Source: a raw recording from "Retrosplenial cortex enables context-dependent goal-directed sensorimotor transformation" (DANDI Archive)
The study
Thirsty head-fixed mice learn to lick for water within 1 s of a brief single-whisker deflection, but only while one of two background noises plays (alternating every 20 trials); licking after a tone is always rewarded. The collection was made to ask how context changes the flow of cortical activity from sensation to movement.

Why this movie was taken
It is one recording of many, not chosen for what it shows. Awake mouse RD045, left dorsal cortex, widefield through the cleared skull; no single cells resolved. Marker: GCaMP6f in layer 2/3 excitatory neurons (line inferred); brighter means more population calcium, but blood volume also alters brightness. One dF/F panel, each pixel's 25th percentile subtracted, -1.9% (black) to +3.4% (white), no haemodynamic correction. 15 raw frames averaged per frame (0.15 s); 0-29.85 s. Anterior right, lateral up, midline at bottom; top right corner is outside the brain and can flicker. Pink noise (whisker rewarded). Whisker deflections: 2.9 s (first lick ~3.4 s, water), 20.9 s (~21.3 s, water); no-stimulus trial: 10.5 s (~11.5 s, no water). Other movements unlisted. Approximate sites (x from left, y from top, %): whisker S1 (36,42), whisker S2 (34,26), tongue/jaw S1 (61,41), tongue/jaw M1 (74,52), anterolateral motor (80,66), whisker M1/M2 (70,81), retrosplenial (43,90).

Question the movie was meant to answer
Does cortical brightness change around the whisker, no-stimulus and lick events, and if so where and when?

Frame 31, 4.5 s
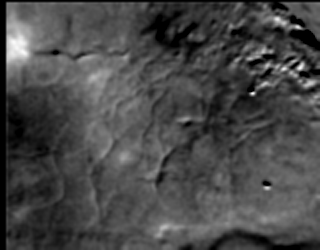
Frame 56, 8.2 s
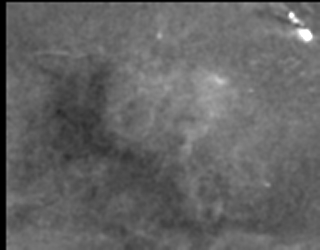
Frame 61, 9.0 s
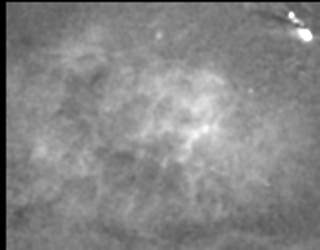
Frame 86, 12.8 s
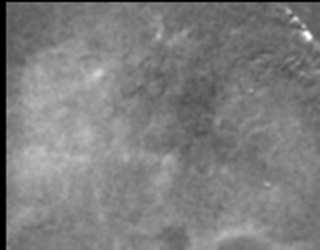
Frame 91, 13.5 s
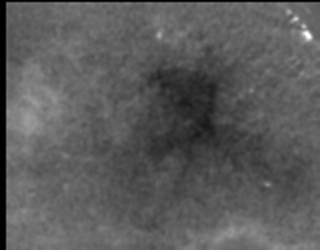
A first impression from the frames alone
A paired S2 and medial-S1 motif about 1.0-1.7 s after all three first licks. Seen: the S2-edge patch and a small focus medial to whisker S1 resist the general decline at 4.5 s and are bright at 5.1 s (lick ~3.4 s). S2 is compact at 12.5-12.8 s with a fainter medial patch (lick ~11.5 s). Both are strong at 22.4-22.5 s (lick ~21.3 s). The notes treat the S2 spot as randomly recurring and do not join these times. It appears after rewarded and unrewarded licks, when displacement differs. Inference: two linked body-map sites may carry feedback from a stereotyped act after licking begins, such as grooming, paw or whisker movement, or a self-made sound. Caveats: three licks only, S2 also flashed at 1.8 s with no lick, and the medial focus shifts slightly between events.

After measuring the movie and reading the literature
Two touch-cortex spots sometimes brighten together
In one mouse, two small patches of touch cortex brightened together about one to two seconds after two of three licks, but the same pair also lit with no recorded lick, so it may reflect body movement or ordinary linked activity and not licking itself.

The claim needs body video, alignment over many trials and blood correction. None was available, so the cause of this pattern is untested.

Two small patches in touch cortex are there. One sits at the posterior edge of S2 and brightens after three of three first licks, at nearly the same pixels. The other lies medial to whisker S1, probably trunk or hindlimb cortex from the supplied landmarks. It is strong after two of three licks; after the unrewarded one it stays below its own largest value outside lick periods. The pair is thus two of three, and the reward-independent part of the reading is not supported in this mouse.

Displacement alone does not make the S2 patch: frames with equal displacement lack it (local contrast 1.03 against 0.07), and it survives regression. The medial patch is less secure: two of three events fall to about two standard deviations, among darkening vessels with no blood correction. One GFP clip gave no pair after three licks.

The pair is not specific to licking. At 1.8 s, with no listed lick, both patches are as large after regression as those following licks. The same mouse's clip without listed licks shows the pair at 8.7 s and, by one of two measures, at 12.75 s. In the three clips from other calcium mice, one of seven testable licks gives a joint pair, and two of those clips fire at other times.

Movement is the leading explanation, about 50%. Three of four strict pair episodes in this mouse go with displacement of the image; at 8.85 s the texture matches the lick displacement better than in any other frame of that clip. Against it, the 12.75 s and 1.8 s pairs lack matching displacement, a displacement near 15.6 s gives no joint pair, and an unlisted lick at 8.85 s cannot be excluded. Ordinary S1-S2 co-activation is the main rival.

Timing does not decide. One trace places the S2 peak within 0.15 s of displacement offset; another puts event 1 0.6 s before it and gives a tighter fit to the lick. With three events I draw no conclusion. Baseline subtraction cannot create the transients, but averaging could merge close events and a 30 s excerpt could group three licks by chance.

The source paper does not report this in the passages read. The nearest paper opened, PMC7332290, already shows hindlimb-cortex signals covarying with hindlimb movement around licking. Only the S2 partner would be new, and it is not established beyond the counts above.

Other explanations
1. Ordinary linked S1-S2 co-activation without any particular movement: 22%. For: pairs at 1.8 s and, in the other clip, 12.75 s without matching displacement; sites co-vary throughout (r 0.83 and 0.77 fixed boxes; 0.66 and 0.37 neighbourhood). Against: the strongest pairs go with displacement in 3 of 4.
2. Feedback tied to licking, independent of reward: 10%. For: S2 3 of 3 here; neighbourhood timing is as tight to the lick as to offset. Against: pair 2 of 3 here, 1 of 7 elsewhere, and present with no listed lick. Reward independence is not supported here, since the one weak pair is the unrewarded lick; one unrewarded lick in RD055 shows it.
3. Vessel, blood or motion artefact making much of the medial patch: 13%. For: medial residual about 2 SD in two events, dark vessels beside it, no correction, and my local-contrast filter brightens tissue next to dark vessels. Against: raw smoothed dF/F also peaks (1.95% and 2.9%), matched-displacement frames, GFP null. The S2 patch at f84 is hard to explain this way.
4. Forepaw grooming, whisking, self-made sound: 5%, untested. Whisker S1 local contrast is 0.07/0.02/0.25, though its raw brightness also rises to about 2.3% in event 3 with the broad brightening.

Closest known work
Nearest opened: PMC7332290 (passages): head-fixed licking mice, hindlimb-cortex GCaMP covaries with hindlimb movement seen on body cameras. Same: limb cortex active with body movement around licking. Left as new at most: the paired posterior S2-edge patch and its timing, neither established here.
PMC8285666 (passages): limb/trunk areas rise before a delayed lick; not after it.
PMC7076082 (passages): whole-body and foot forces around reward licking, variable between mice; no cortex imaging.
PMC6814845 (passages): hindlimb-evoked maps; no S1-S2 pair in passages read. It cites Mohajerani 2013 on spontaneous motifs, not found or opened: a lead only.
PMC10097678 (passages): forelimb proprioception map. PMC13326863 (abstract): whisking with body twitches. PMC6972923 (abstract): whisker map in S2.

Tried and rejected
Lick locking of the pair: not supported (2 of 3 here, 1 of 7 elsewhere, pairs without listed licks). Locking to displacement offset: suggested by the fixed-point trace, not robust to the neighbourhood trace; withdrawn as a conclusion. Pure displacement smear: rejected for S2, less firmly for the medial site. Global brightening alone: rejected by local contrast, though broad brightening contributes in events 2 and 3.
Processing check: subtracting each pixel's 25th percentile is a constant offset and cannot create a transient; 15-frame averaging limits timing to 0.15 s and could merge sequential sites into apparent pairs; 0.8 px smoothing is far smaller than the patches; there is no depth projection. A 30 s excerpt holds only three licks, so chance grouping is a real risk, and thresholds (MAD) come from the same clip. The detector finds visible pairs (4.95 and 22.35 s; RD055 4.5 s) but misses the visible large limb patch in rec_16214810, so its nulls are not complete.

